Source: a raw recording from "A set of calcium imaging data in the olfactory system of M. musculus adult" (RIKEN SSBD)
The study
In vivo two-photon GCaMP imaging of the adult mouse olfactory system, from sensory neurons to mitral/tufted (M/T) cells, comparing activity during nasal airflow and during odors.

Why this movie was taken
It is trial 3 at airflow rate 300 (probably mL/min) in field posterior3, one of repeated trials at rates 100, 200 and 300, apparently to compare flow rates. It shows M/T cell dendrites in olfactory bulb glomeruli, in a living mouse. GCaMP (variant not recorded) brightens when calcium rises. Both panels show the same 509 x 509 µm field, 1.99 µm per pixel. Left: fluorescence in gray, fixed contrast, lightly smoothed. Right: dF/F against the mean of 0-9 s, 4 µm blur, offset not subtracted: black no change, red +30%, yellow +80%, white +150% or more, blue -25%, cyan -50%. 104 frames, 0.429 s apart, 0.0 to 44.2 s of a 45 s recording, 3-frame running mean. Airflow times were not recorded; onset near 13 s is only an estimate from imaging data of the series, so delays cannot be measured; the end is unknown. No motion or bleaching correction. Single sniffs are not resolved; fast flicker or banding may be aliasing.

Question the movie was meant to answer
Does calcium signal in M/T dendrites change during nasal airflow at this rate and, if so, where, when and in which direction?

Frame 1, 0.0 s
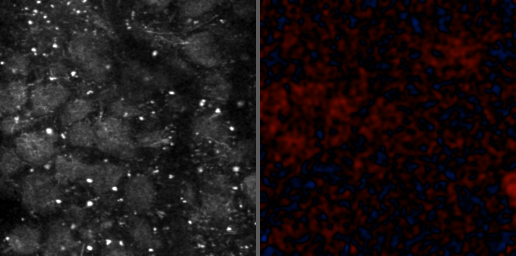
The mitral and tufted (M/T) cells of this olfactory bulb are at rest before the airflow, with calcium close to baseline in most glomeruli. Each M/T cell normally sends its apical dendrite into one glomerulus, where the tuft receives glutamate from sensory axons expressing a single odorant receptor. Periglomerular and short-axon cells, which are not identifiable here, inhibit these tufts and the sensory terminals. The rounded, faintly fluorescent patches, roughly 50-90 µm across, are GCaMP-filled tufts packed into neighbouring glomeruli. Fine strands between them are probably dendrites, and the bright puncta may be processes cut in cross-section or very strongly labelled structures. The dark gaps probably hold unlabelled cells and vessels.

Airflow tests whether these circuits respond without an added odor. In other work, many olfactory sensory neurons respond to mechanical stimulation, so flow could excite some glomeruli, while local inhibition could lower calcium in others.

One glomerulus at the field's edge, and more weakly a cluster of adjacent glomeruli, sit slightly above their 0-9 s mean. This could be spontaneous or breathing-driven activity, though early bleaching could add to it. The remaining fine mosaic of small rises and falls follows no glomerular outline and is mostly noise.

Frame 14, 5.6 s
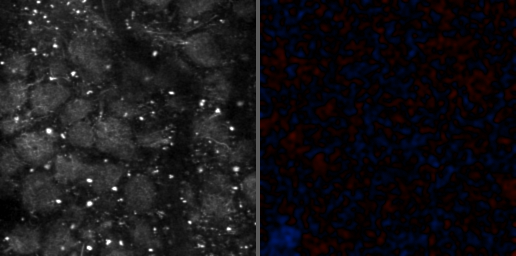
The M/T tufts remain at baseline, but this resting state is restless: single glomeruli drift above and below their own mean with no shared direction. The glomerulus in the lower corner, beside the dark gap, rises to about +8% near 2.6 s and is about 6-7% below its mean by 5.6 s, while one at the nearby edge dips by a similar amount around 3.9 s and recovers. Both changes fill a whole glomerulus, unlike the pixel-scale noise, and stay within about 10% of the mean.

Such unity fits tufts of sister M/T cells sharing sensory input and, as known from other work, being coupled by gap junctions and glutamate spillover. Spontaneous bursting or breathing-driven input, possibly aliased, probably drives the swings. A dip need not mean inhibition, because the reference mean includes the glomerulus's own active moments.

The broad elevation at 0.0 s, about 2% over the field, had largely gone by about 1 s. A similar brief elevation opens five other trials of this field, so a recording-start effect, such as fast initial fading of the indicator, fits better than a burst shared by the tufts. The glomerular swings set the background against which any airflow response must be judged.

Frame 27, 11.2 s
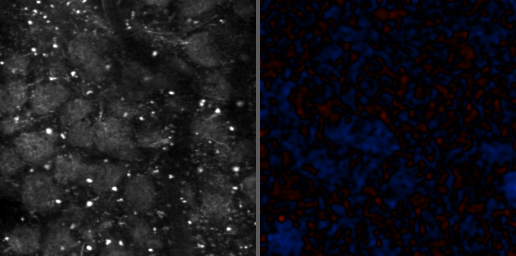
The M/T tufts are still fluctuating glomerulus by glomerulus, but by 11.2 s several have slipped slightly below baseline together. The large central glomerulus is modestly up at 7.3 s, down by 8.6 s, nearer its mean at 9.4 s and low again at 10.3-11.2 s. The corner glomerulus follows its own course: low at 5.6 s, raised at 9.4-10.3 s and low again at 11.2 s.

Reversals within about a second, at different times in different glomeruli, argue against bleaching or whole-field motion as the main cause. They fit bursts and pauses in separate sister-cell groups, probably driven by sensory input, perhaps with breathing-locked activity that is aliased here.

At 11.2 s the central glomerulus, some neighbours and an edge glomerulus are low together. Lateral inhibition through periglomerular or short-axon cells could do this, but so could a lull in shared input or chance overlap of troughs. The dips reach only about 5-9% below the mean, no larger than earlier swings, and with airflow onset uncertain they cannot yet be called a response.

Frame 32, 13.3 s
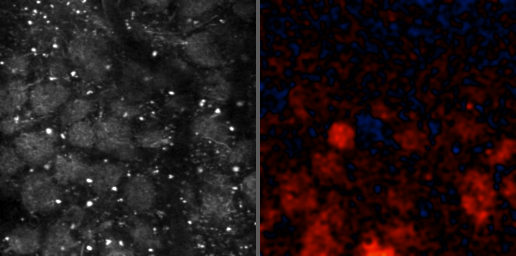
Many M/T tufts are now excited almost together, the first change here that stands clear of the resting fluctuations. The dips seen at 11.2 s had mostly faded by 12.9 s without an organised rise. By 13.3 s calcium is up in many glomeruli, about +10-15% in several and about +20-30% in a small glomerulus near the centre and one at the field's edge. The rise appears at this same moment in five other trials of this field, at rates 100, 200 and 300, so the airflow is the likely trigger and a coincident sniff or arousal is improbable.

Sensory axons probably release glutamate, opening NMDA receptors and voltage-gated calcium channels in the tufts. Mechanosensitive sensory neurons could supply this drive, as could ambient odor carried by the air; in earlier rodent work airflow alone activated sensory axons in about half of the glomeruli (reviewed in PMC13116878).

The small glomerulus rises sharply within its outline while part of the large central neighbour stays slightly low, which argues against motion. That low calcium predates the rise, so it need not be new lateral inhibition. Glomeruli on the strand-rich side are still quiet, and the signal grows steadily along the scan direction, which fits an onset that fell mid-frame better than a real lag between glomeruli.

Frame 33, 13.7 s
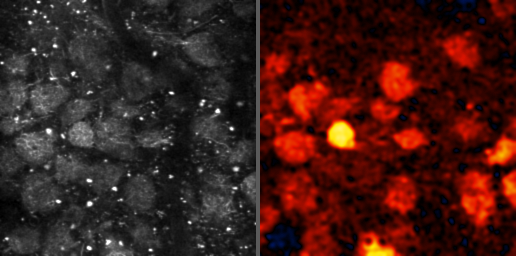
The excitation has spread through most of the field and become sharply graded between glomeruli. The small glomerulus beside the large central one climbs from about +20% to about +95%, filling its outline, and one at the field's edge reaches about +70%, while many others reach only about +20-50%. Such grading probably reflects how strongly each glomerulus's receptor-specific sensory axons are driven, by flow or ambient odor, and how local inhibition scales that drive.

Glomeruli on the strand-rich side have now joined, so their quiet at 13.3 s was a brief delay, compatible with an onset caught mid-scan, and not unresponsiveness. The large central glomerulus has recovered to about +13% despite its strongly active neighbour, which argues against its earlier dip being inhibition evoked by this response.

Not every tuft follows: the glomerulus near one lower corner has slipped to a few percent below its mean, while its dim neighbour holds a modest rise of about +15%. The slip is still within the range of the resting swings, so lateral inhibition or a loss of sensory drive cannot yet be read from it.

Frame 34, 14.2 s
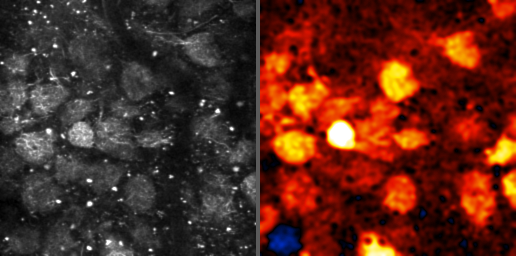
The M/T response is still building, but unevenly. The small glomerulus beside the large central one now exceeds +150%, the top of the scale, and several others climb from about +30-50% to about +65-85%. Glomeruli on the strand-rich side, late to join, gain strongly, while several on the opposite side gain much less, so their calcium is already levelling off. Continued transmitter release and GCaMP's slow kinetics could prolong the rise, but the three-frame averaging also stretches an onset that was probably complete within about a second.

The large central glomerulus has now joined at about +40%, strongest along strands that are probably dendrites. A thin process leaving another glomerulus also brightens, consistent with calcium entry during dendritic spikes.

The corner dip has deepened to about -12% and now fills one rounded glomerulus, for the first time below anything seen there at rest. Its growth as neighbours rise makes evoked suppression likely. Lateral inhibition could cause it, but so could reduced sensory drive: in other work calcium suppression in M/T cells was nearly always accompanied by suppressed glutamate input (PMC8059884).

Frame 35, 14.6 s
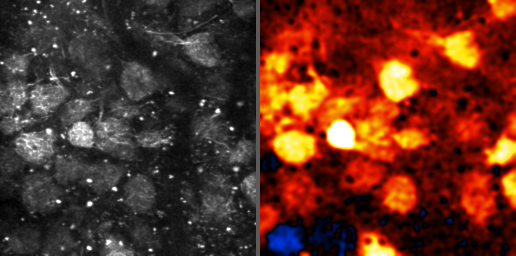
The M/T response is diverging: excited tufts on the strand-rich side and around the centre keep gaining calcium, while those nearer the corner dip hold or slip. The large central glomerulus climbs from about +40% to about +60%, still strongest along its dendrite-like strands. Two already active neighbours rise past +80%, and the small glomerulus climbs to roughly +230%. Ongoing glutamate release, amplified by dendritic calcium entry and slow GCaMP kinetics, probably sustains this rise, with the averaging adding some apparent delay.

The corner glomerulus falls further, to about -17%. Its dim neighbour, raised by about +15% until 14.2 s, turns abruptly to just below baseline, and a patch at the nearby edge barely slips, while a neighbour at about +30% weakens slightly. A brief excitation cut off by suppression fits feedforward or lateral inhibition by short-axon or periglomerular cells, and makes a resting trough unlikely. Reduced sensory drive, after a short initial burst, remains possible, and the shallow new dips need to persist. Outlines stay in place, so motion is an unlikely cause.

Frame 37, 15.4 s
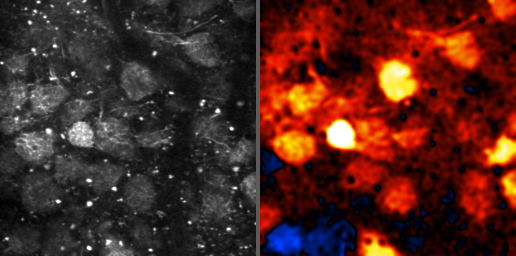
The M/T response has passed its peak in most glomeruli, but its decay is selective. The large central glomerulus and its active neighbours slip slightly by 15.0 s and clearly by 15.4 s, several falling from about +60-100% to about +40-60%. The small glomerulus is still off the dF/F scale, but its fluorescence shows only a slight decline, from roughly +230% to +215%, and the round glomerulus and one at the far edge remain above +100%. Uneven loss this fast rules out bleaching as the main cause. Waning sensory drive, presynaptic inhibition of axon terminals or feedback inhibition of tufts could produce it, while stronger drive or slow GCaMP decay could sustain the others.

Suppression meanwhile consolidates: the corner glomerulus levels off at about -21%, the dim one beside it falls to about -10%, the edge patch dips by about 6%, and the nearby glomerulus that stood at about +25% fades almost to baseline. The shallow dips have therefore persisted, which strengthens the case for an evoked regional suppression, whether by inhibition or by local loss of sensory input.

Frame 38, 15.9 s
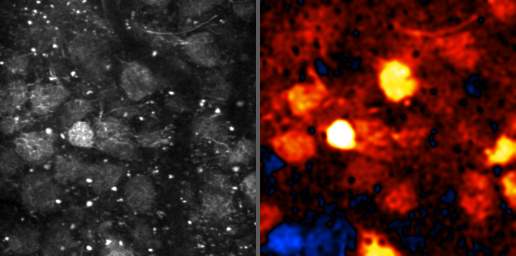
The M/T response is separating into glomeruli that decay fast and glomeruli that decay slowly. Two active glomeruli near the small off-scale one keep losing calcium, the one beside the edge dip dropping from about +60% to about +40% and the other falling less. The large central glomerulus and the strand-rich one fade to about +25-30%, and the diffuse signal between glomeruli, probably from dendrites in and out of focus, weakens too. The round glomerulus and one at the far edge are still above +90%, losing only about a tenth per frame, and the small one stays near +200%. Because the tufts share one indicator, such different rates make slow GCaMP decay alone a weaker explanation. Continued sensory drive probably sustains the slow tufts, while adapting receptor input or presynaptic and feedback inhibition ends activity elsewhere.

The corner glomerulus stays near -21%, and the dim one beside it near -10%, whereas the edge patch no longer deepens. Suppression thus persists while excitation wanes, fitting inhibition driven by the slowly decaying glomeruli, slow recovery or locally reduced sensory input.

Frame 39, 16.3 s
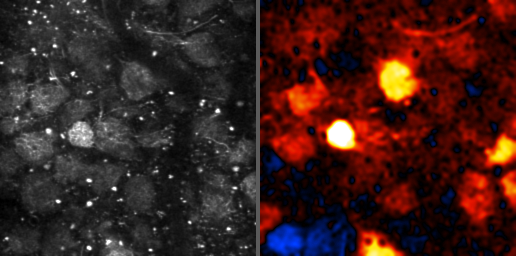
The fast-decaying M/T tufts keep returning toward rest while the slow ones lose less, so the split seen at 15.9 s is holding. The glomerulus beside the edge dip drops from about +40% to about +25%, and its active neighbour weakens less. The large central glomerulus falls to about +20%, keeping its clearest signal along dendrite-like strands. The round glomerulus is still near +90% and the small one near +190%; the far-edge pair decays at an intermediate pace, to about +80% and +50%, while another glomerulus at the edge holds near +90%.

Fading and persistent glomeruli lie side by side, so the decay does not follow one regional wave of inhibition. Differences in receptor-specific sensory drive, or in presynaptic and feedback inhibition within each glomerulus, fit better. Weakly active tufts near the centre also sink toward baseline, but the scattered small dips among them are no larger than noise.

The corner glomerulus and its dim neighbour stay suppressed without spreading. Continued inhibition or reduced local input could hold them there.

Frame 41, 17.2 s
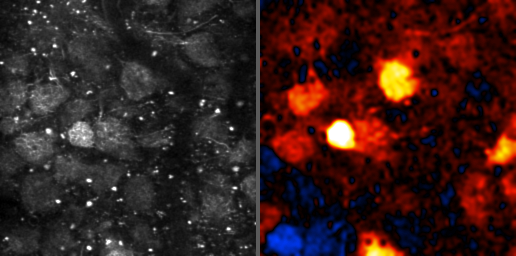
The M/T tufts are still dividing into lasting and fading groups. The far-edge pair now splits: one glomerulus falls from about +50% to about +25% and its partner from about +80% to about +65%, while the large glomerulus beside them fades too. A weakly active glomerulus farther in sinks almost to baseline, and the thin process also dims. The round glomerulus holds near +85% and the small one near +175%, so adaptation or inhibition appears to act at different speeds in different glomeruli.

The large central glomerulus halts its decline and climbs slightly over two frames, from about +22% to +28%, and an active neighbour beyond the small one starts to rise as well. Slow GCaMP decay cannot produce a rise; renewed sensory drive, perhaps an aliased sniff, or eased inhibition could, and the shared timing favours a common input.

Shallow, patchy dips of a few percent now enter the glomerulus between the edge patch and the suppressed corner. Waning excitation that uncovers weak inhibition would fit, though a resting trough remains possible.

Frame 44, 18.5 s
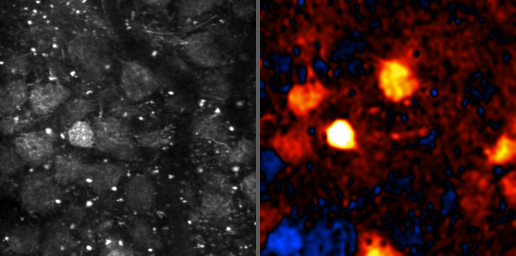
The large central glomerulus has ended its brief second rise: its tufts hold near +30% until 17.6 s, then fall to about +10% by 18.5 s. Two active glomeruli near it also brighten by about 10% and peak at 17.6 s, so several receptor groups shared a short burst of input, perhaps an aliased sniff. The other trials of this field lack a matching rise in the central glomerulus, which makes it a passing event and not a fixed phase of the airflow response. GCaMP can evidently clear quickly in these tufts, which implies that the adjacent small glomerulus, near +175%, is receiving continued excitation.

The round glomerulus slips to about +70%, which could be slow adaptation, and one edge glomerulus falls from near +90% to about +65%, while the far-edge pair changes little. The strand-rich glomerulus and its thin process fade nearly to baseline, as their drive probably ends.

The corner pair stays suppressed, but the patchy dips beyond it mostly clear, so any spread was brief. A fine process beside the central glomerulus stands out next to a matching dip, which fits a sideways tissue drift of under 1 µm and not dendritic calcium.

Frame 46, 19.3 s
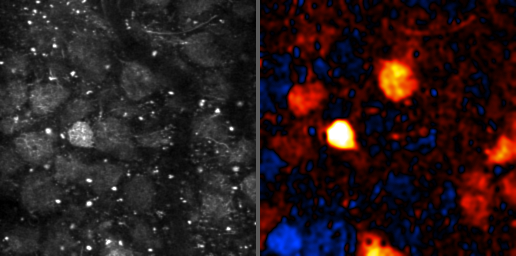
The M/T response is shrinking to fewer glomeruli, and now even the lasting ones weaken. The round glomerulus slips from about +70% to about +60%, the active glomerulus near the small one falls from about +45% to under +30%, and the small glomerulus itself, still off the scale, eases from about +175% to +160%. Sensory drive is probably adapting, with presynaptic inhibition perhaps adding to the loss.

The large central glomerulus carries on to baseline with patchy, very shallow dips, and a glomerulus below it sinks just under its mean. This resembles the troughs seen at rest, so a pause in input explains it as well as lateral inhibition does.

Against this trend, the large glomerulus beside the far-edge pair climbs back from about +10% to nearly +20%, while both of the pair fade. Because neighbours move in opposite directions, bleaching or a uniform loss of drive cannot be the whole story. The same glomerulus rises at this moment in the three other trials at rate 300, so the cause is probably locked to the stimulus, such as rhythm in the airflow or in breathing aligned with it, and not chance bursting. The corner pair stays suppressed.

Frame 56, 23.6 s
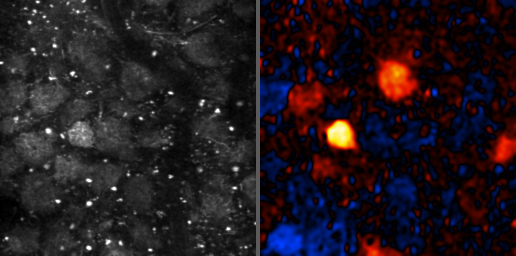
The M/T response is weakening even in its strongest glomerulus. The small glomerulus beside the large central one falls from about +160% to about +110%, faster at the end, while the round one slides gradually from about +60% to about +43%. This loss fits adapting sensory drive, with presynaptic inhibition of axon terminals possibly adding to it.

Faster swings ride on the decline. The large glomerulus beside the far-edge pair dims to about +9% by 20.6 s, recovers to nearly +20% at 22.3-22.7 s and is almost at baseline by 23.6 s. Peaks about 3 s apart recur at the same times in the three other trials at rate 300, so this rhythm is locked to the stimulus. Pulsed flow, or breathing in step with it, sampled too slowly to show its true rate, is likelier than independent bursts.

Between 22.7 and 23.6 s several active glomeruli drop together and dips widen around the centre, while a glomerulus below the small one rises to about +10%. The joint drop also repeats across trials, which makes the end of airflow a good explanation and a chance lull a poor one. The corner pair stays suppressed even as excitation wanes, its corner glomerulus flat near -21% since 15 s, as if its resting activity were silenced; reduced sensory input or persistent inhibition could do this.

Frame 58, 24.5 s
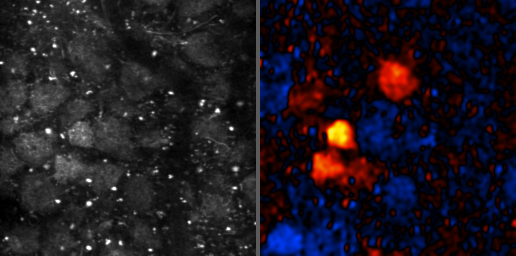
Two neighbouring M/T glomeruli now become active while most of the response collapses. The glomerulus below the small one climbs from about +11% to about +35% within a second, and the one beside it starts to join at about +12%. The modest rise at 23.6 s was therefore the start of a real event. Slow GCaMP decay cannot explain a late rise, so these tufts probably receive new sensory drive or are released from inhibition. The same glomerulus rises at 23.6-24.0 s in five other trials of this field, at all three rates, so a spontaneous burst is unlikely and a response to the end of airflow is the best guess, although that end was not recorded.

Meanwhile the small glomerulus drops to about +75%, the round one to about +30%, and the last active ones at the edges return almost to baseline. A sudden loss of sensory drive would produce this broad fall. The edge patch, suppressed during the response, has just crossed above its mean. The large central glomerulus is now about 9% low across most of its outline, which makes movement a weaker explanation; lateral inhibition from its newly active neighbours is possible, but the dip began before their main rise. The corner pair remains suppressed.

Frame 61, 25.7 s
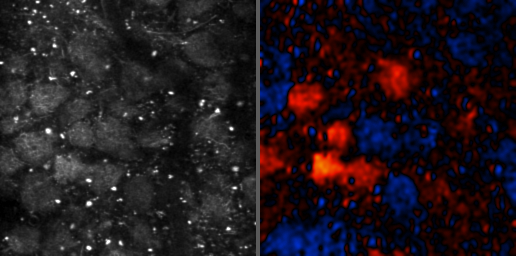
The M/T response is changing hands: the glomerulus that led it shuts down quickly while a different group becomes active. The small glomerulus falls from about +75% to about +25% in 1.2 s, far faster than its earlier gradual decline. Its GCaMP can therefore clear quickly, so the long slow phase probably reflected continued excitation, which is now largely lost. Airflow ending would do this, as would strong presynaptic or feedback inhibition. The round glomerulus loses less, settling near +20%.

Meanwhile the glomerulus below it holds near +36%, its neighbour climbs to about +19%, and two others toward the nearby edge rise to about +20%. One of these is the edge patch that was slightly suppressed during the main response, so its tufts have reversed sign. Both the recruitment and this reversal recur at the same time in other trials, including those at rates 100 and 200, which argues against a chance sniff or burst; new sensory drive at flow offset or rebound could explain them.

The corner glomerulus becomes less suppressed, about -12%, as the small one collapses, compatible with easing inhibition or returning input. The large central one stays low, so any release is not general.

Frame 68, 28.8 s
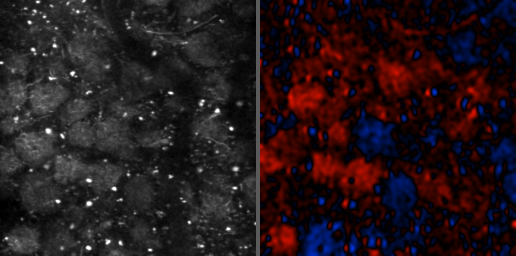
The M/T response is giving way to a weak, redistributed activity. The clearest change is in the corner glomerulus, suppressed since early in the response: it recovers to baseline by about 27.5 s and climbs to nearly +20% by 28.3-28.8 s. Easing inhibition could restore baseline, but the overshoot, which exceeds its resting swings, needs excitation too, from returning sensory input or rebound firing. Recovery at nearly this time in five other trials of this field argues against a resting-type burst. Its dim neighbour stays low, so the pair is not held by one shared regional inhibition.

The late-active group now fades. The glomerulus below the small one falls steadily from about +36% to about +15%, while its neighbour peaks near 27.9 s at about +25%. The small one briefly recovers to about +30% at 27.5 s, then nears baseline, so its drive flickers out. The large central glomerulus remains low despite these losses, making inhibition from them a weaker explanation. Faint elevation elsewhere, perhaps out-of-focus dendrites or slight focus drift, cannot be bleaching; sideways drift of about 1 µm only outlines the bright puncta.

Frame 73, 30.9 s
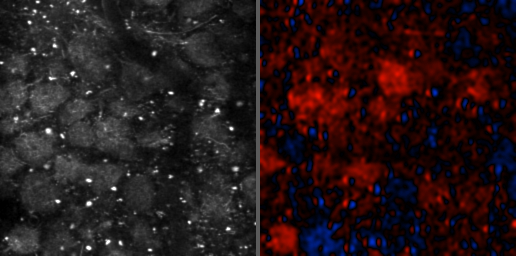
The M/T tufts are returning toward a resting pattern, with suppression lifting in several glomeruli while excitation stays weak and mobile. The large central glomerulus, low since about 24 s, stays depressed by about 7% until 29.2 s, then recovers to baseline by 30.0 s and just above it by 30.5-30.9 s. The low glomerulus below it and one near the far edge recover more slowly and incompletely. Returning sensory input or easing inhibition could do this. Fading of the late-active group makes release from its inhibition somewhat more plausible than I judged at 28.8 s, but the losses are small.

A small glomerulus next to a steadily active one rises to about +20% at 29.6-30.0 s, then fades slightly, whereas a glomerulus nearer the edge slips from about +13% to slightly below baseline by 30.9 s. Such opposite, roughly second-long changes resemble resting bursts and pauses, and argue against focus drift alone. The corner glomerulus stays near +20% and its dim neighbour near -9%, so that pair remains uncoupled.

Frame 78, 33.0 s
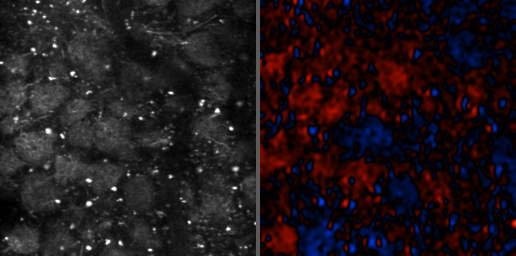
The large central M/T glomerulus slips back below baseline, so its recovery at 30.5-30.9 s was a brief upswing and my reading that suppression was lifting was premature there. Its calcium starts to fall at 31.3 s, is clearly low by 31.8 s and stays about 6% down, the size of its resting troughs, while the dip extends into an adjoining glomerulus by 33.0 s.

A pause in sensory input or renewed local inhibition could do this. No neighbour brightens strongly beforehand, and the active glomerulus toward the strand-rich side fades from about +20% to about +10% as the dip forms, so inhibition driven by a neighbour's burst is not supported. The strand-rich glomerulus also sits a few percent low by 32.6-33.0 s, which could reflect a partly shared lull.

The glomerulus nearer the edge meanwhile climbs from just below baseline to about +5%, so neither bleaching nor uniform focus drift explains the pattern. The corner glomerulus weakens only slightly and its dim neighbour stays low. These swings resemble resting activity.

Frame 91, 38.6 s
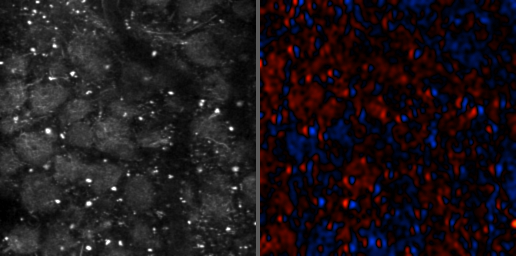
The M/T tufts keep bursting and pausing locally as the remaining excitation wanes. Two touching glomeruli near the large central one follow separate courses: one weakens to near baseline at 33.9 s, brightens to about +20% by 36.0-36.9 s, then fades sharply by 37.8 s, while its partner holds near +10% and fades slightly by 38.6 s. Each tuft group probably receives its own receptor-specific bursts of input, though sniffs may be aliased.

The large central glomerulus stays about 7% low through 36.9 s, then returns to baseline by 38.6 s as this pair quiets. Release from lateral inhibition could explain that, but another glomerulus bordering the pair slips below baseline from about 36 s and deepens as they fade, so a shared inhibitory source fits poorly. Independent lulls in input are likelier.

The active glomerulus toward the strand-rich side falls almost to baseline, and the corner one, which peaked near +20% at 35.6 s, weakens after 36.0 s while its dim neighbour stays low. Most swings are now close to resting size, which fits a bulb no longer driven by airflow, although its end was not recorded.

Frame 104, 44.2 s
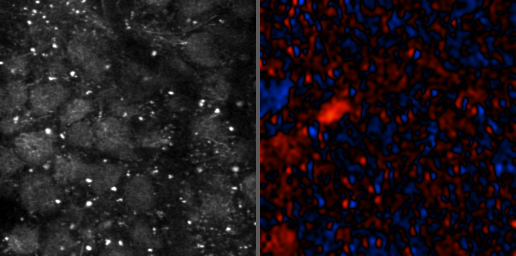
The M/T tufts end the recording in local bursts. A small glomerulus bordering the large central one, apparently one of the pair fading at 38.6 s, climbs from slightly raised at 42.5 s to about +30% by 44.2 s, filling its outline. The neighbour that was low at 38.6 s rises above baseline by 41.2 s and reaches about +10% at 43.3 s. Receptor-specific sensory bursts probably drive both.

The large central glomerulus dips by 42.5 s, before the small one's main rise, and recovers partly as that rise peaks, so inhibition from it is unlikely. An edge glomerulus dips by about 10% meanwhile, and the corner one peaks near +20% at 39.5 s, falls to baseline, then returns to about +14%.

The +30% burst exceeds the pre-flow swings of 10% or less in this glomerulus; smaller bursts in it come at other times in other trials of this field, so it is probably spontaneous, with arousal, sniffing or lasting airflow effects possible contributors. Near-simultaneous recruitment across most glomeruli near 13 s, repeated in every trial compared, remains the best evidence for an airflow response, mostly excitatory with local suppression.

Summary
Sensory axons expressing one receptor converge on a glomerulus and excite the tufts of its M/T cells, while local interneurons inhibit tufts and axon terminals. Before about 13 s, tufts rise and fall glomerulus by glomerulus, by about 10% or less. At 13.3-14.6 s most become excited almost together, from about +15% to roughly +230% in one small glomerulus, while one corner glomerulus falls, reaching -21% by 15.0 s. Mechanically driven sensory input or ambient odor could supply the drive.

Most glomeruli peak near 14.6 s and lose half their signal within 1-2 s; a few decay slowly, with a ripple about 3 s apart in some. The corner stays flat near -21% and its dim neighbour, after a brief rise, near -10%. At 23-25 s remaining activity collapses: the small glomerulus falls from about +130% to +25% between 22.7 and 25.7 s, as neighbours below it become active, an edge patch reverses from slight suppression to about +20%, and the corner later overshoots to about +20% (28.8 s). Airflow ending is the likeliest cause. Thereafter tufts show local bursts and pauses, including one of about +30% at 44.2 s.

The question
Yes, with a cause inferred from timing. Calcium in the M/T dendrites changes abruptly near the estimated airflow onset: rest is weak and patchy at 0.0 s, whereas at 13.3-14.2 s most glomeruli across the field are excited within about a second. The direction is mostly up and strongly graded, with a decrease in the corner glomerulus, joined by its dim neighbour from 14.6 s. Both effects outlast the initial rise.

Five other trials of this field (rate 300 trials 1, 2 and 4, one each at 100 and 200) show the onset at the same time, the same corner suppression and the same recruitment at 23.6-25 s, so chance sniffs or arousal do not explain them. Without recorded airflow times, delays cannot be measured, and flow cannot be separated from ambient odor or a sniff evoked by the flow. The initial rise was similar at rate 100, but most slowly decaying glomeruli faded sooner and the dim one was barely suppressed; one trial at that rate cannot establish dependence on rate.

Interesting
1. Neighbouring glomeruli had very different time courses: the small and round ones stayed strong for many seconds while others faded. Receptor adaptation or presynaptic inhibition may differ between them. The difference is clear and repeats; the cause is uncertain. Repeat trials while imaging axon terminals and M/T tufts in separate colours, with GABA-B receptors blocked.

2. The corner glomerulus, visible at rest, sank to a flat floor during flow and later exceeded baseline, in every trial compared. Its tufts may have tonic activity that flow silences, followed by rebound or fresh input. The dip is convincing; its cause is a guess, and in other work suppressed M/T calcium usually came with suppressed glutamate input (PMC8059884), so inhibition need not be postsynaptic. Record glutamate input there and silence short-axon cells.

3. Two adjoining glomeruli below the small one, weaker during the first response, became active near 24-26 s as it declined. Recurrence at the same time at three flow rates favours an offset response over a spontaneous burst; disinhibition remains possible. Vary airflow duration while recording respiration: an offset response should move with flow end, whereas disinhibition should follow optogenetic silencing of the small glomerulus.

